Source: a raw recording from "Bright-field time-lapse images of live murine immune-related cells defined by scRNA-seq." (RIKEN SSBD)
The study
The depositors filmed single live mouse cells in bright field, then isolated them with an automated cell picker and profiled them by single-cell RNA sequencing, which gave each cell its type. One set covers three cell lines (T cell, leukemia, hematopoietic progenitor); the other covers primary blood CD4+ T, CD8+ T and B cells.

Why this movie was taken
It is one of many recordings in a collection pairing label-free images with sequencing-defined cell type. This cell was typed as the leukemia line; the three lines were apparently imaged as a mixture (inferred from the file name). Greyscale transmitted light, Nikon Ti2-E, 20x objective, one focal plane, no reporter; brightness is optical contrast and depends on focus. 30 frames, 1 min apart, 0 to 29 min. The field is a 32 x 32 µm crop, enlarged 4x to 0.08 µm per pixel, with fixed contrast. The crop appears re-centred on the cell in each frame (inferred), so travel across the dish cannot be read. No treatment or control is recorded; medium, temperature and substrate are unknown.

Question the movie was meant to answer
What do the shape, outline and internal texture of a cell of this type look like over half an hour, and do they change?

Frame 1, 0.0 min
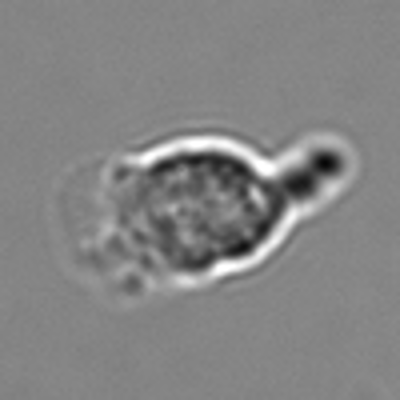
This leukemia cell is polarised like a crawling amoeboid leukocyte. A broad, thin sheet spreads from one end, so faint in transmitted light that it must hold little thickness or dense material. The thick body behind it, roughly 11 by 13 µm, carries a granular interior that probably combines nucleus, mitochondria and vesicles, though no nuclear boundary can be resolved. At the opposite end a narrow neck leads to a stubby knob about 5 µm long containing two dense spots, resembling a uropod, the contractile tail of a migrating leukocyte.

In other leukocytes, Rac and Arp2/3-driven actin assembly pushes the front sheet out, while RhoA and myosin II squeeze the rear and pull the tail in; each module suppresses the other, keeping the two ends distinct. Small dense bodies at the base of the sheet may be vesicles or ruffles entering the thin zone.

One frame cannot show movement. The sheet could instead be a large bleb, and the knob a retraction remnant or attached fragment; the cell's crisp, refractile edge argues against gross lysis. The recording asks how stable this form and texture are over half an hour. Renewal of the sheet and persistence of the tail would support active polarity, but re-centring hides net migration.

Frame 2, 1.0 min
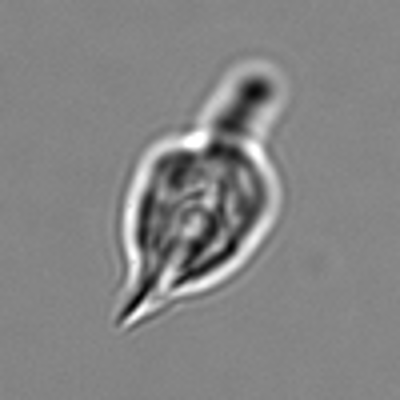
The leukemia cell has lost its broad front sheet within a minute and drawn that end into a sharp point, so the sheet was short-lived rather than a stable lamella. The likeliest reading is that actin assembly at the front failed or narrowed, and cortical tension then pulled the sheet in around a spot that still holds the substrate. Streaks in the cytoplasm now converge on the tip, and the once granular interior looks drawn out along this axis, as expected if the contents are under tension. A fold in the sheet, or the cell tipping so that the sheet is seen edge-on, could look similar, and a focus change may add to the new texture.

The knob stays joined to the opposite pole and swings with the body as the long axis turns by roughly 45°, still about 170° from the front. That favours a uropod or firmly tethered remnant over passing debris. The cell's front-rear axis therefore persists while its front is remodelled; whether it also moved forward cannot be read.

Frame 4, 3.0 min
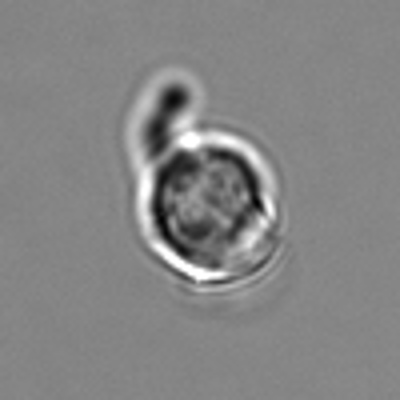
The leukemia cell has let go of its pointed end and rounded up, then started a new protrusion on a different side. By 2 min the point is gone and the body is compact, about 11 to 12 µm across. The streaks that converged on the tip have given way to mottled texture, which supports tension on the contents, though a focus shift could contribute. Probably the last adhesion failed and cortical actomyosin pulled the cell round.

A faint, ragged skirt then appears at the edge, and by 3 min a pale, granule-poor lobe with a smooth rim bulges from that side, well away from the old point. Granules are probably excluded by a fresh actin network, or by cytosol filling a bleb; one-minute sampling cannot separate them.

The knob stays attached, but its base has shifted around the body and it now leans, suggesting a flexible tether. Since the pointed stage the front has turned by about 80° and the tail by only about 40° in the same sense, so the new lobe lies some 150° from the knob. Rotation of the whole cell could explain half of that turn; the rest is probably repolarisation.

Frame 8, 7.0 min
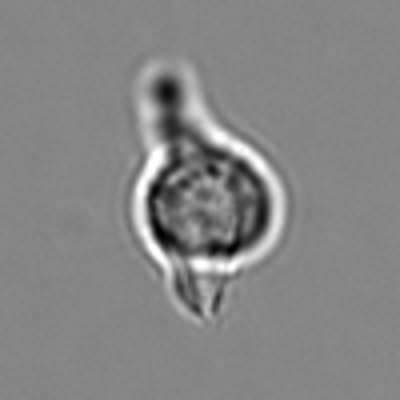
The leukemia cell keeps rebuilding its front roughly opposite the knob, and none of these fronts lasts. At 4 min the body lengthens and a deep crease runs in from the front, with a shallow waist on the opposite flank. The crease is gone a minute later, so it was probably a surface fold or two overlapping lobes under uneven cortical contraction, rather than a division furrow. The front then narrows to a point, widens into a thin, ragged edge by 6 min, and ends as a wedge about 4 µm long with dense ribs converging on its tip, while the body rounds up behind it.

This repeats the opening sheet-to-point change, suggesting cycles of actin-driven spreading and contraction. The ribs may be actin bundles or folds in a collapsing sheet; either fits a thin lamella better than a smooth, fluid-filled bleb.

At 6 min a faint, blurred strand shows beyond the knob, the first hint that the tail may continue into a thin fibre above or below focus; by 7 min it has almost vanished. The knob now joins the body through a tapering cone, as a uropod would, although a pulled tether could draw out the same shape.

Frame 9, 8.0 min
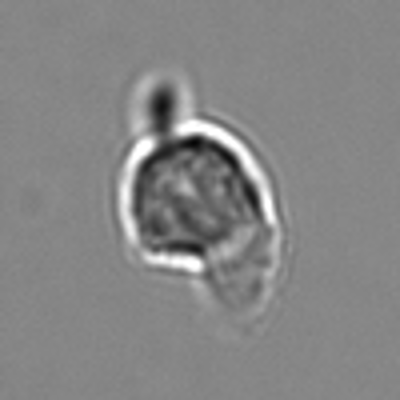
The leukemia cell has reopened its front within a minute: the ribbed wedge gives way to a pale tongue about 6-7 µm long, set to one side of the old tip. This is another turn from contraction to spreading, probably driven by renewed actin assembly. The tongue merges softly with the body, and the strongly refractile rim is lost only there, so it is likely a thin extension continuous with the cytoplasm. Most granular contents stay behind, with only a few faint densities entering. A faint fringe beyond its tip suggests a still thinner sheet, although a flattened bleb remains possible.

The neighbouring front margin is blunt and highly refractile, so protrusion is confined to one sector, perhaps where cortical tension is lowest or adhesion strongest.

At the rear, the tapering cone has rounded away, leaving the knob on a narrow neck closer to the body. The cone was therefore transient, and elastic recoil of a tethered remnant would fit as well as a relaxing uropod.

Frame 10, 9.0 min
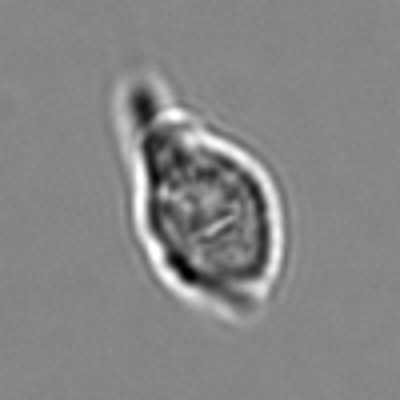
The leukemia cell appears to have poured its body into the sector opened by the pale tongue. That sector now holds dense, textured cytoplasm behind a strongly refractile rim, and only a short, oblique lip remains in front. The blunt shoulder beside the tongue has smoothed into the flank. Rear contraction probably pushed contents forward, though retraction of the tongue with simple elongation could look similar, and re-centring hides which end moved.

At the rear, the body again tapers broadly into the knob, with dark granules packed into the taper. The cone therefore recurs, and granular cytoplasm reaches the knob's base; this restores some support for a uropod, although a pulled tether could also draw out the body.

A straight, sharp line about 3 µm long crosses the smoother front half. It may be a surface crease or a groove in a nucleus lying ahead of the granules, an arrangement known in migrating leukocytes; a focus shift may have helped reveal it.

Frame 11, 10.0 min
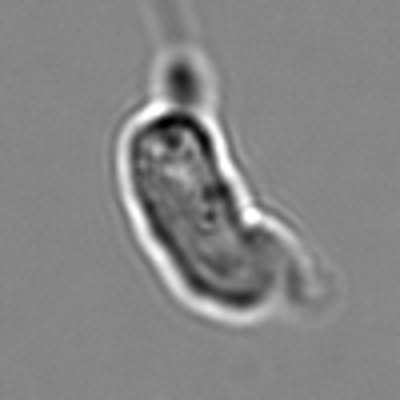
The leukemia cell has stretched into a bent cylinder and is steering its front sideways. The body narrows from about 9.5 to 7 µm across, and a pale, granule-poor lobe, fading into a thin tongue, now angles off one flank near the front. This probably reflects actin assembly in one sector while the cortex squeezes the body, though rolling could also narrow its profile. A sharp notch where the lobe meets the flank may mark a contracted cortical band or simply the angle of the bend.

At the rear, the broad cone has rounded off again, and a faint, blurred strand extends beyond the knob to the edge of the crop, far plainer than the trace at 6 min. The knob is therefore probably a swelling along a stretched tail or retraction fibre still anchored behind the cell, although an out-of-focus strand touching it is possible.

The straight internal line has vanished and dense granules now lie along the concave flank, which favours a transient fold over a fixed nuclear groove, unless rotation or focus hid it.

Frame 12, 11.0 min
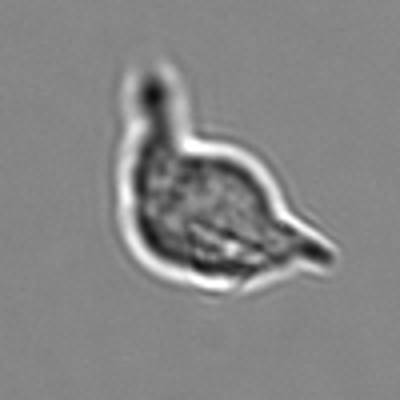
The leukemia cell has collapsed its spreading front again: the pale lobe and thin tongue have become a dense, narrow beak about 4 µm long, while the body has shortened and widened to roughly 10-12 µm. This is the third spread-to-point change, each completed between one-minute frames. Cortical actomyosin probably pulled the front in as actin assembly weakened, perhaps around a lingering adhesion. Several streaks about 5 µm long again run toward the tip, so this texture recurs with contraction; that favours surface folds or tensed cytoplasm over a chance focus shift, although rolling could expose them too.

At the rear, the neck has lengthened and merges smoothly with one flank, with the knob near its end. This continuity strengthens the case for a true tail. The faint strand beyond it is no longer visible, having detached, retracted or left focus, so anchorage there remains unproven. Beak and tail lie about 135° apart, much as the lobe and tail did a minute ago, so the front collapsed where it stood and the off-axis bearing taken at 10 min was kept.

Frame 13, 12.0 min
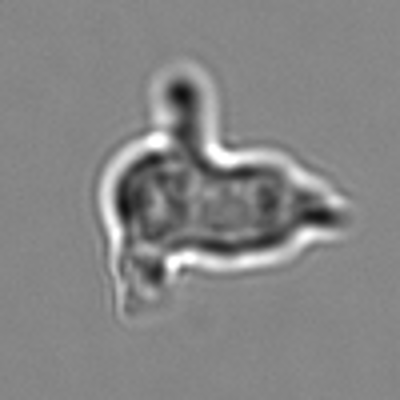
The leukemia cell has opened a new front on a different side while the old one persists as a beak. A pale, thin-edged lobe about 4-5 µm long now extends from the formerly smooth, rounded end far from the beak, and the strongly refractile rim fades around it. Renewed actin assembly probably drove it out where the cortex had yielded, although its uneven internal texture could also belong to a collapsing bleb.

The body has stretched to about 14 µm and narrowed to 7 µm on the beak side, so the beak may now be a lingering adhesion, held like a second tail while cytoplasm shifts toward the new lobe; the direction of that flow is not resolved.

The streaks have disappeared although the beak remains, so they were more likely transient folds than a lasting feature of the contracted tip. The knob keeps its long neck, now rising from mid-flank, which weakens the idea of one fixed front-rear axis.

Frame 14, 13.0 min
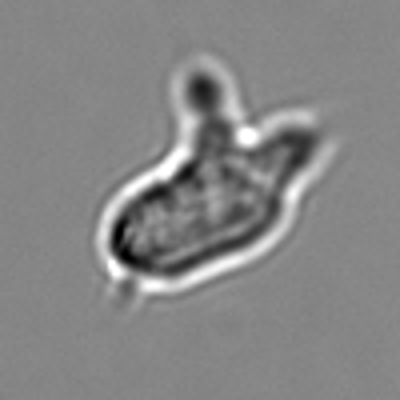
The leukemia cell has given up most of its newest front and reopened the old one. The pale lobe that appeared a minute ago is now a stub about 2 µm long on a smooth, strongly refractile end. Meanwhile the beak at the far end has broadened into a granule-poor lobe roughly 4 µm wide, whose outline fades at its tip, and it has swung about 40° toward the tail. The two fronts probably compete for actin-assembly machinery or through membrane tension, as in neutrophils (PMC4900667), so one grows as the other is pulled in. Alternatively, the body flowed into the new lobe and left the stub as its remnant, while the beak was stretched and flattened by a lingering adhesion; re-centring hides which end moved.

The beak's widening weakens my reading of it as a second tail. The knob still persists, but its neck now flares into the body beside the reopened lobe, only about 60° away. Front and tail are therefore no longer opposed, and the cell looks multipolar rather than steadily polarised.

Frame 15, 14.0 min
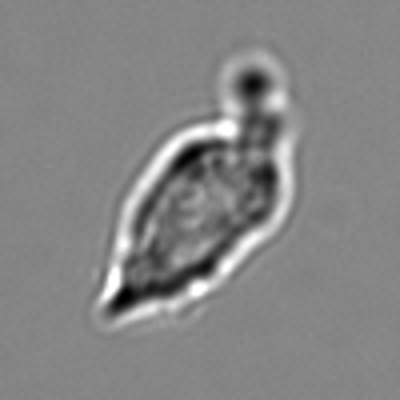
The leukemia cell has reversed the contest of the last minute: it has pulled in the reopened lobe, leaving only a blunt, refractile shoulder, and drawn the opposite end, where the small stub sat, into a dense point. The stub may have marked an adhesion around which contractile cortex gathered the cell. Renewed protrusion there is also possible, since a faint, ragged fringe beside the point may be residual thin sheet.

The body is now a spindle about 9 µm wide, with the knob at the end vacated by the lobe, some 160° from the point. The cell has thus regained a two-ended axis, so its multipolar state was brief. Which end leads cannot be read.

Dark granules cluster near the knob's neck, while a smoother oval region fills mid-body. It may be nucleus, but no envelope is resolved and rolling or focus could reveal it.

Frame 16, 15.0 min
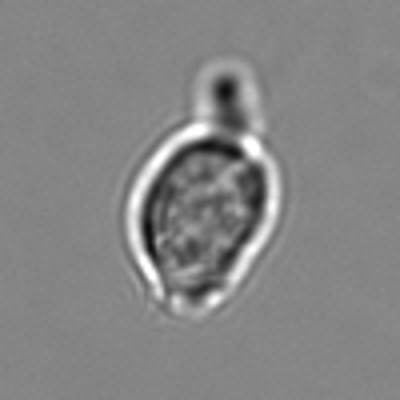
The leukemia cell has released its sharp point and relaxed from a spindle into a compact egg, shortening from about 19 to 15 µm along its length while widening by only about 1 µm. The adhesion holding the tip probably failed, letting cortical tension round the body, although actin-driven broadening of the tip is also possible. The tip was therefore not a lasting anchor. A blunt end about 4-5 µm wide takes its place, where the strongly refractile rim breaks up around a thin, pale lip. This may be a new front starting, as after the rounding at 2-3 min, or the remnant of the collapsed point.

At the other pole, the body has rounded off beneath the knob, and the granular cytoplasm that filled its broad neck has apparently drawn back. The knob now sits almost opposite the blunt end, strengthening the two-ended axis.

Mottled texture replaces the smoother mid-body oval, weakening its reading as nucleus, though rolling or focus could hide one.

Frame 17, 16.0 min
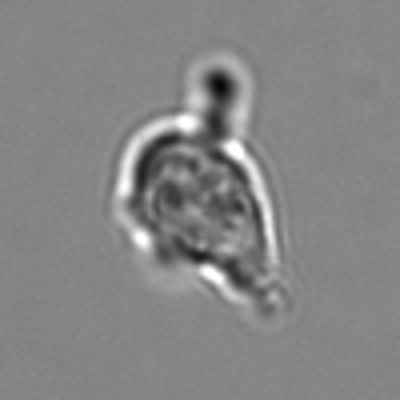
The leukemia cell has replaced its single blunt end with two separate extensions, so the end facing away from the knob is being remodelled again. On one flank the body tapers into a dense arm about 5 µm long, ending in a small, irregular tip with a faint fringe. About 8 µm away, the refractile rim opens around a faint lobe that holds almost no granules. Actin assembly has probably split between two sites, with contractile cortex drawing in the concave, strongly refractile margin between them. Alternatively, a lingering adhesion stretched the arm while the lobe spread alone, or the cell rolled.

The pale lobe lies nearly opposite the knob, whereas the arm is about 135° from it, so which will lead is unclear.

At the rear, the neck has lengthened slightly and its dark core now runs into the cytoplasm through a break in the rim. This continuity supports a true tail and suggests that last minute's rounding did not seal it off.

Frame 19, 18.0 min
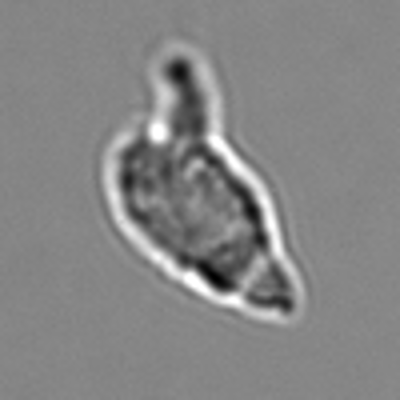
The leukemia cell has resolved its two competing fronts into one. At 17 min both still held: the front had become a broad, blunt end with a ragged corner on the lobe side, a thin fringe on the arm side and a dense cleft between them. By 18 min the lobe side had been pulled in, leaving a smooth, strongly refractile flank, while the arm side had become a wedge about 4-5 µm long. Actin assembly probably persisted in one sector as cortical contraction closed the other; alternatively, a lingering adhesion gathered the cell around the arm.

A straight, pale line about 3 µm long crosses the wedge's base, probably a fold or the edge of overlapping membrane rather than an internal wall.

The neck, now about 6 µm long, has widened at its base and contains grey material continuous with the body. Cytoplasm probably entered it, strengthening the case for a true tail, although stretching or rolling could contribute. The mid-body is again smoother, as in the spindle at 14 min; it may be nucleus, but no envelope is resolved.

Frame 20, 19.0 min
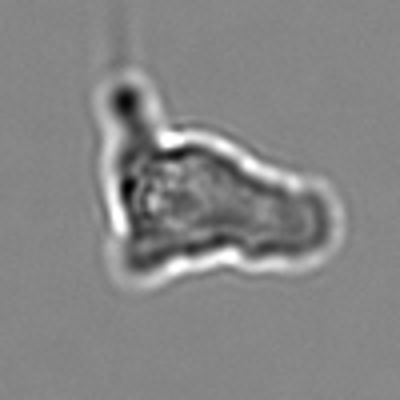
The leukemia cell has turned its wedge into a broad, blunt front and elongated to about 17 µm, giving its clearest front-rear layout for several minutes. The front lobe, about 6 µm wide, is smooth and granule-poor, and the pale line at the wedge's base has gone, as expected of a transient fold. Renewed actin assembly probably widened the lobe while rear contraction pushed cytoplasm into it, though pressure-driven blebbing could also give a smooth cap.

Coarse granules now crowd against a flat, taut rear margin, where curved bands run parallel to the edge. Contraction between the tail's base and a new blunt corner about 10 µm away could draw this margin straight; so could tension between two adhesions.

The knob and front have swung in the same sense, by roughly 30° and 40°, suggesting that the whole cell turned. A faint, blurred strand again runs beyond the knob to the crop edge, as at 10 min and briefly at 6 min. Its return strengthens the case for a trailing retraction fibre that moves in and out of focus, although its anchorage remains unproven.

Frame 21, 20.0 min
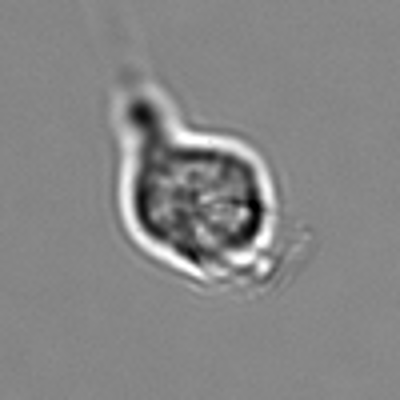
The leukemia cell has pulled in its broad front lobe and rounded its body to about 9-11 µm, so even its clearest front lasted no more than a minute or two. Cortical contraction probably drew the lobe back into the body. The taut rear margin now bulges outward and its blunt corner is gone, as expected if an adhesion there let go, although rolling could hide both.

A thin, ragged fringe remains beyond a break in the refractile rim, reaching roughly 4 µm from the body. It may be residual lamella or the start of new spreading. It lies nearly opposite the knob, so the front has shifted by about 40° while the tail barely moved. Fine streaks fan toward this sector, one ending at a dense spot on the rim; their return with retraction again favours folded surface or tensed cytoplasm.

The strand beyond the knob persists, tilting and now bearing a faint swelling near the knob. This favours a beaded retraction fibre over an unrelated strand.

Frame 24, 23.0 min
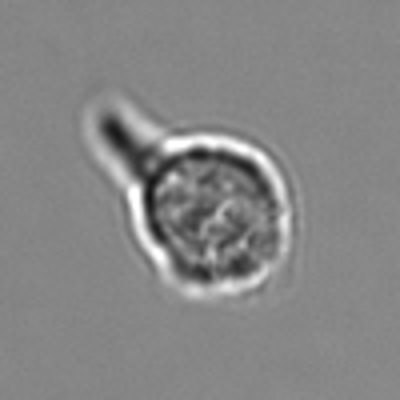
The leukemia cell completes another cycle of extension and rounding, but keeps its soft edge in one sector, nearly opposite the tail. From 20 to 22 min the body lengthens to about 16 µm, and the fringe's sector becomes a ragged, weakly refractile margin beside a small dense tip. This favours my reading of the fringe as new spreading, probably actin-driven, with the tip perhaps a local adhesion. By 23 min both are gone and the body is about 12 µm across, with only a faint fringe left; rounding within one minute suggests release of adhesion under cortical tension. Fine, winding lines now cross its front half, perhaps surface membrane folding as the sheet collapses, though focus could contribute.

The knob and neck now form a straighter rod about 6 µm long, its dark core meeting the cytoplasm at a gap in the rim. It has probably been refilled or stretched, though tilting into the focal plane could lengthen it. The strand beyond fades as the tail swings about 15-20°, consistent with release, retraction or defocus.

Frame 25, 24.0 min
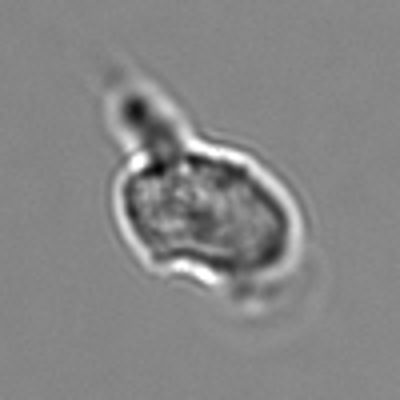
The leukemia cell has begun spreading again, sending a broad, very thin sheet from the sector where the faint fringe remained, nearly opposite the tail. Its faint curved edge lies up to about 4-5 µm from the body, with small densities at its base, much like the opening frame. Actin assembly probably drives it; such a thin, wide fan fits a lamella better than a rounded bleb. The winding lines have gone as the sheet expands, as expected if they were membrane folds being drawn out, though refocusing could also hide them.

The body has stretched to about 15 µm, and one flank beside the sheet has become concave and strongly refractile, with bands parallel to it as at 19 min. Contracted cortex, or tension between two adhesions, could draw it in.

The neck is wider and grey with cytoplasm, opening broadly into the body, so the tail was probably refilled. The faint strand beyond the knob reappears with its swelling, making defocus likelier than release for its earlier fading.

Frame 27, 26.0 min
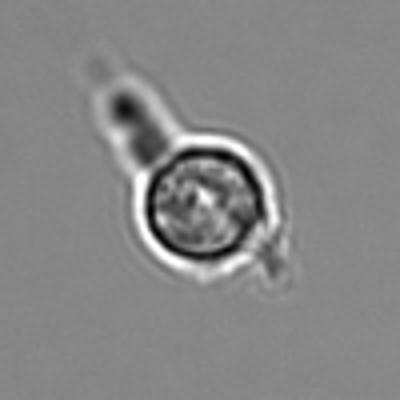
The leukemia cell runs another spread-to-round cycle, ending as its most nearly spherical body so far. By 25 min the thin sheet has collapsed into a small refractile point with short ribs outside and a crease about 4 µm long running inward, probably membrane buckling around a contracting adhesion. Meanwhile the body stays about 16 µm long, with a blunt, granule-poor lobe to one side and a broad cone of cytoplasm entering the tail.

By 26 min point, lobe and cone are gone and the body is about 10 µm across. Cortical tension probably rounded it as adhesion failed, making it taller, which would strengthen its refractile edge. A ragged tuft, about 3 µm long, now stands nearly opposite the tail. It lies some 45° round from the vanished point, on the side of the withdrawn lobe, so it is more likely gathered membrane or a new attachment than the same adhesion, unless the body rolled.

The neck retains dense material, but a nearly continuous rim now separates it from the body, suggesting a constricted base or overlap in depth. The strand's swelling lies roughly twice as far from the knob at 25 min, then closer again; if it is the same swelling, this suggests an elastic tether stretching and recoiling.

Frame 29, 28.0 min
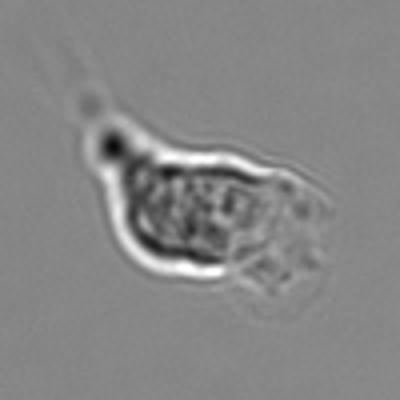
The leukemia cell finishes retracting its front, then opens one of its broadest thin sheets within a minute, in roughly the same sector opposite the tail. At 27 min the body is a smooth teardrop, and the ragged tuft has dwindled to a faint speck just outside a closed refractile rim. By 28 min the rim has dissolved there into a pale fan about 12 µm across, with a barely visible curved edge and scattered small densities. Actin assembly probably restarted where residual membrane or adhesion remained, flattening cytoplasm into a lamella; its thinness argues against a bleb.

The tail opened before the new sheet appeared: at 27 min its dark neck merges with the body, and by 28 min only the knob stands clear. The rim across the neck at 26 min was therefore a reversible constriction or overlap, not a lasting seal. The neck's cytoplasm probably rejoined the body, perhaps helping supply the front. A compact brilliant spot at 27 min sits in the notch beside the tail, where the rim often brightens, so it is more likely light gathered by that sharp concave edge than a vacuole. The strand and its swelling still extend beyond the knob.

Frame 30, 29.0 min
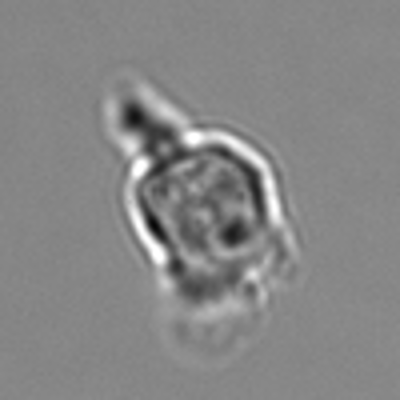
The leukemia cell ends the movie steering its front rather than abandoning it. The broad fan has become a narrower pale sheet, about 8 µm wide and 5 µm long, swung by roughly 70° while the tail turned only 10-15°. Crumpled, refractile folds remain on the flank it vacated. Actin assembly probably persisted on one side while the other buckled inward, though rolling could contribute.

The body has shortened, and the neck stands clear again, about 5 µm long with dense material, so cytoplasm was probably squeezed or drawn back into it. The strand beyond the knob is no longer visible.

A pale contour now encloses a rounded interior about 9 µm across, with a dense spot near 2 µm. These could be nucleus and nucleolus, but a focus change or folded surface could mimic them.

Over half an hour, front shape and texture changed within minutes, while the tail persisted throughout. This indicates recurrent polarity, but not net migration.

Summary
This leukemia cell behaves like an amoeboid leukocyte with a lasting tail and a short-lived front. In other leukocytes, Rac- and Arp2/3-driven actin spreads the front, while RhoA and myosin II contract the cortex and rear; that is the probable machinery here, but no reporter shows it. The cell opens with a broad thin sheet (0 min), gathers it to a point (1 min), rounds (2 min) and protrudes elsewhere (3 min). Similar spreading and collapse recur at 6-7, 10-11, 19-20 and 24-26 min, and spreading starts again at 28 min, with extensions often lasting only a minute or two. Fronts lie roughly opposite the tail at 0-9 min. Polarity loosens at 10-13 min, when extensions at different ends compete and one stands only about 60° from the tail, then returns as a spindle (14 min). Two extensions at 16-17 min resolve into one by 18 min, and from 20 min protrusion mostly stays on the side away from the tail. The knobbed tail remains attached throughout, while its neck narrows, widens and appears to exchange cytoplasm with the body. The cell ends with a steered, pale sheet (29 min). Re-centring hides net migration.

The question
The movie answers this partly. Shape and outline clearly change within minutes: a sheeted oval (0 min), spindle (14 min), compact body with a ragged fringe (20 min) and renewed sheet (29 min), alongside a persistent tail. The crisp refractile rim opens mainly where thin protrusions or the tail join the body. Texture also changes, from granular (0 min) to a single line (9 min), a smoother mid-body (14 min), converging streaks (20 min) and a rounded interior with one dense spot (29 min), but one focal plane cannot separate reorganisation from rolling or defocus. Three other leukemia-typed cells in the collection also throw out and withdraw thin extensions, and one carries a similar knob and strand; two lack a lasting tail. One T-line and one progenitor cell stay rounder and steadier. Restless outlines may therefore mark this line, but so few cells cannot establish it.

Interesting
1. The front repeatedly spreads, then collapses to a point or rounds up (0-2, 6-7, 10-11, 24-26 min). This could reflect excitable actin assembly coupled to contraction, or adhesion failure. The recurrence is clear, the cause uncertain. Image F-actin and myosin II every few seconds, with Arp2/3 or ROCK inhibition and varied substrate adhesiveness.

2. The tail persists while its neck seems to empty and refill (26-29 min), and a faint strand sometimes extends beyond the knob (6, 10 and, with varying clarity, 18-28 min). It may be a uropod with a retraction fibre, or a tethered remnant. I am confident it persists, moderately confident that cytoplasm is continuous, and unsure of its identity. Label membrane, cytoplasm and ezrin or CD44, photobleach the knob, and image in three dimensions.

3. Fronts lie about 130-180° from the tail in most frames, the clear exception being 12-13 min. The tail may inhibit nearby protrusion, an anchored strand may hold the cell's rear in place, or rotation may create the pattern. This is suggestive in one cell. Measure front-tail angles in many cells without re-centring, then sever the tail by laser.

